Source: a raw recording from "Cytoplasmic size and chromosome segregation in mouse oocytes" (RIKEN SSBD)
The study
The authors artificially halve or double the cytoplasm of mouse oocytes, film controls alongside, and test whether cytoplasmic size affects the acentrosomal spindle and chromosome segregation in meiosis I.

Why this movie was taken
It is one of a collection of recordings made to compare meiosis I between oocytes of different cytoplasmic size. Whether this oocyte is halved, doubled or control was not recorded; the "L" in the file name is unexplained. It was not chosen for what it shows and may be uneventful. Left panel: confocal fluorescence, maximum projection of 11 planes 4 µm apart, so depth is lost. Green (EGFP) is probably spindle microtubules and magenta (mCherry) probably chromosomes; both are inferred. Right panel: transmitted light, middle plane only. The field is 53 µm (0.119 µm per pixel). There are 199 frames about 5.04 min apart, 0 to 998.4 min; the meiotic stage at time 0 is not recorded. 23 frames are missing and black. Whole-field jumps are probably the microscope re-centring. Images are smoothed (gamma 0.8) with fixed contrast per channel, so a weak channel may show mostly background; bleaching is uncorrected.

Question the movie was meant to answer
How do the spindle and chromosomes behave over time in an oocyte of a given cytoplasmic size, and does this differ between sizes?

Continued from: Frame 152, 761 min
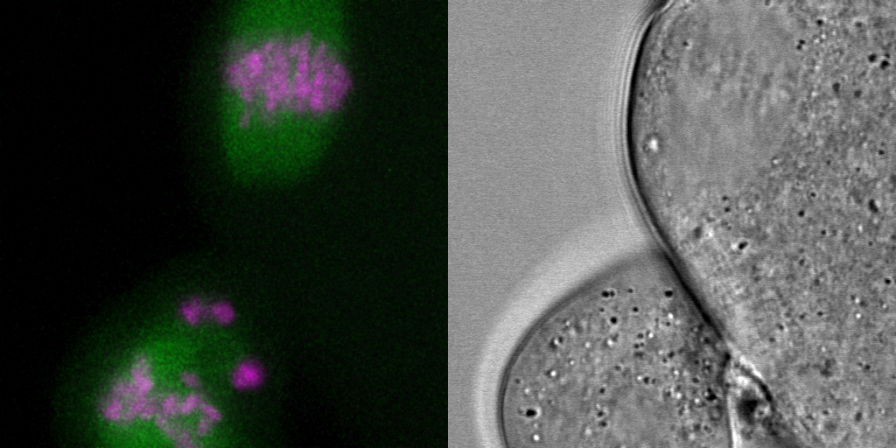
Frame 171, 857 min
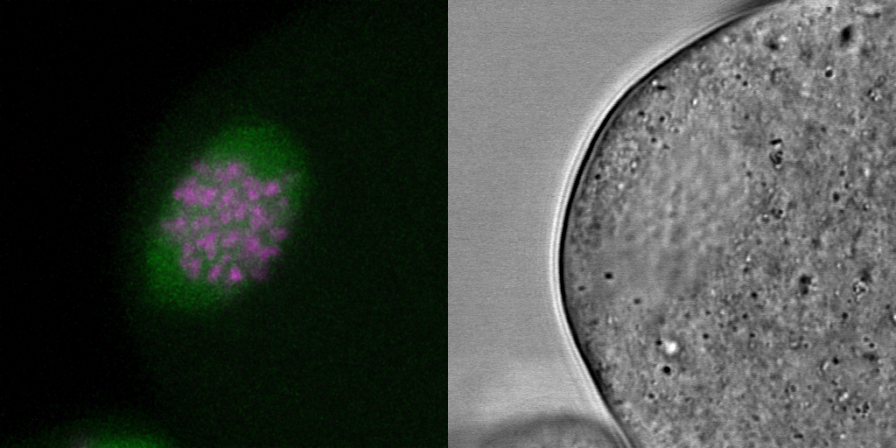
The oocyte is maintaining its metaphase II spindle just beneath the cortex, with no sister separation about 100 minutes after I first called that stage. The plate was about 7 µm deep from 782 to 807 min, then opened steadily to a disc about 14 µm across by 857 min, inside a slightly foreshortened spindle. This is probably the spindle turning toward face-on, not lost alignment. The disc resolves roughly 35–40 bodies, near the 40 sister pairs expected from two chromosome sets, although overlap makes this approximate. No outlier is visible, which supports recapture of the earlier stray. Emi2 probably holds APC/C inactive.

The polar body's chromosomes remained mobile before mostly leaving the field. Its round body met the main cluster in projection by 807 min, and the two-lobed body loosened into clumps. This weakens my suggestion of degeneration or micronuclei, though rotation could explain the apparent joining; no stable plate formed.

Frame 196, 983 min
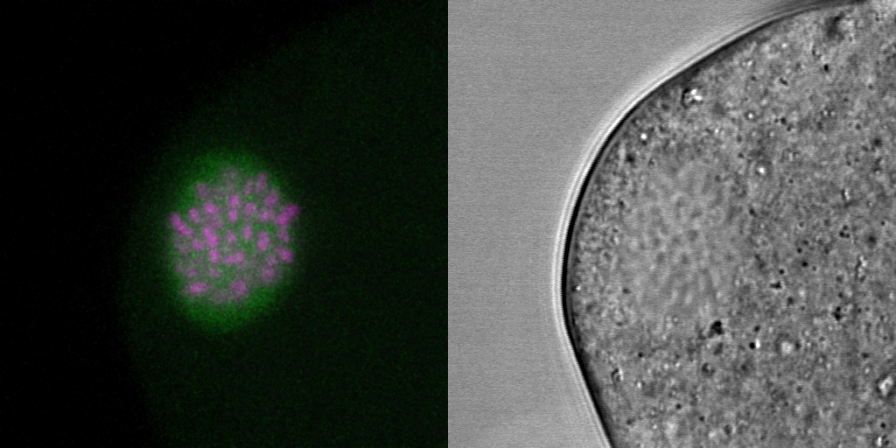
The oocyte is still holding in metaphase II, with no sister separation more than 200 minutes after I first called that stage. Its spindle turned until it was almost end-on by 903–943 min, its projected length falling from about 25 to 19 µm. It then rocked, reading 23 µm at 963 min and 21 µm now, while the chromosome disc stayed about 15 µm across. Many chromosomes are sharp together in the single transmitted-light plane, which fits a near face-on plate rather than lost alignment.

In this view the plate is a filled rosette of roughly 40 short bodies, the outer ones pointing outward like spokes. Probably each pair of sister kinetochores is held between the poles while the chromosome arms splay outward, away from the crowded microtubules. The count again fits two chromosome sets sharing one spindle, although overlap prevents a check for aneuploidy.

The spindle remains beneath the cortex, its nearest chromosomes about 6 µm away, and Emi2 arrest probably persists. The polar body has left the field, so its fate stays unknown.

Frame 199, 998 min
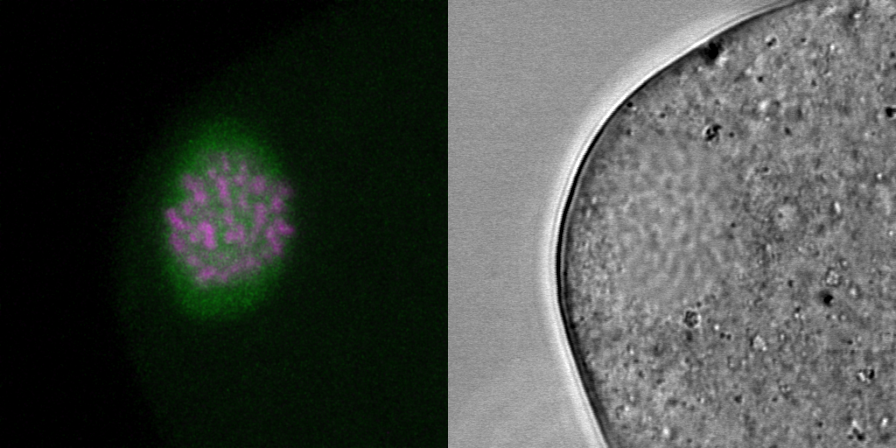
The oocyte is still arrested in metaphase II as the recording ends, nearly four hours after I first called that stage, with no sister separation. Its spindle is probably still rocking about an end-on view. Its projected length rose from about 21 to 23.5 µm, much as it did around 963 min, with more chromosome-poor microtubules at both ends, while the chromosome disc stayed about 15 µm across. The chromosomes overlap more and the rosette is less clear, which also fits tilt rather than lost alignment.

The nearest chromosomes remain about 6 µm from the cortex, although surrounding granules changed position or left focus. In other mouse eggs, actin-driven streaming helps hold the spindle there; here streaming and rotation cannot be told apart.

Overall, two chromosome sets probably shared one spindle through both divisions, with roughly six and a half to seven hours between envelope breakdown and anaphase I. Without a confirmed cell size or matched controls, this recording alone cannot show a cytoplasmic size effect.

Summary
This oocyte built one acentrosomal spindle from what were probably two chromosome sets, divided, and arrested at metaphase II. It began in prophase I with two germinal vesicles pressed together. Both had broken down by 45 min, probably through CDK1, and microtubules then grew into one mass, chromosomes first at its surface (106 min) and later throughout it. The mass elongated to 33 µm by 192 min, became rounder again, then narrowed. About 40 bodies were distinguishable by 358 min, and they were aligned on a bipolar spindle about 30 by 20 µm by 413–429 min.

Homologues separated between 439 and 444 min, presumably through APC/C and separase. The groups stopped about 30 µm apart by 474 min. The central spindle swung perpendicular to the cleft by 469 min, and the furrow narrowed it from 15 to 2–3 µm by 529 min. The last microtubule link was gone by 545 min, although abscission was not shown.

The oocyte directly assembled a meiosis II spindle, aligned its chromosomes by about 741–761 min, and held them without sister separation until 998 min, probably through Emi2. The polar body's chromosomes scattered instead.

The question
The movie partly answers the question. It shows clearly how this oocyte behaves: convergence on one spindle (35–106 min), prolonged prometaphase (to about 400 min), alignment (413–429 min), anaphase (439–464 min) and metaphase II (about 746–998 min). Anaphase came about 6.6–6.8 hours after envelope breakdown. No laggard was seen, but five-minute sampling, missing frames at 449–459 min, projection and overlap mean accurate segregation is not established.

It does not answer whether behaviour differs with size. The whole cell never fits in the field, and its visible edge fits radii from about 30 to 45 µm. Two companion oocytes, also of unrecorded treatment, began with one nucleus, had radii near 28 and 33–37 µm, and reached anaphase about 6.8 and 7.9 hours after breakdown, so this oocyte's timing is not obviously unusual. The two nuclei (0 min) suggest fusion. If so, chromosome number probably rose along with cytoplasm, so any size effect would be confounded. The counts are approximate, but the same counting gives about 20 bodies in the companions and about 40 here.

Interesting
1. Two chromosome sets apparently shared one bipolar spindle through both divisions. Spindle assembly may merge neighbouring chromatin masses rather than give each its own spindle. One spindle is clear; two sets are likely. Label the two nuclei differently before fusion, count kinetochores, and vary the distance between nuclei.

2. Sister chromosome groups behaved differently. The oocyte's formed a plate, while the polar body's opened into clumps among microtubules (645–666 min) and formed no stable plate. Polar bodies in two companion recordings also hold separate chromosomes among microtubules, so this probably does not depend on the doubled chromosome number. The polar body may lack enough spindle-organizing factors or MTOCs. The contrast is fairly sure, its cause a guess. Stain MTOCs, measure CDK1 activity, and inject oocyte cytoplasm into polar bodies.

3. The polar body looked large (about 35 by 28 µm at 529 min, against roughly 20–24 µm in two companions) after a transient two-bulge cortex (444–464 min) and about 85 minutes of furrowing. Two chromosome sets or a wide spindle might enlarge the cortical domain. Moderately sure of the size, which comes from one plane. Image actin, myosin and Ran-GTP in three dimensions, comparing fused oocytes with one or two nuclei.

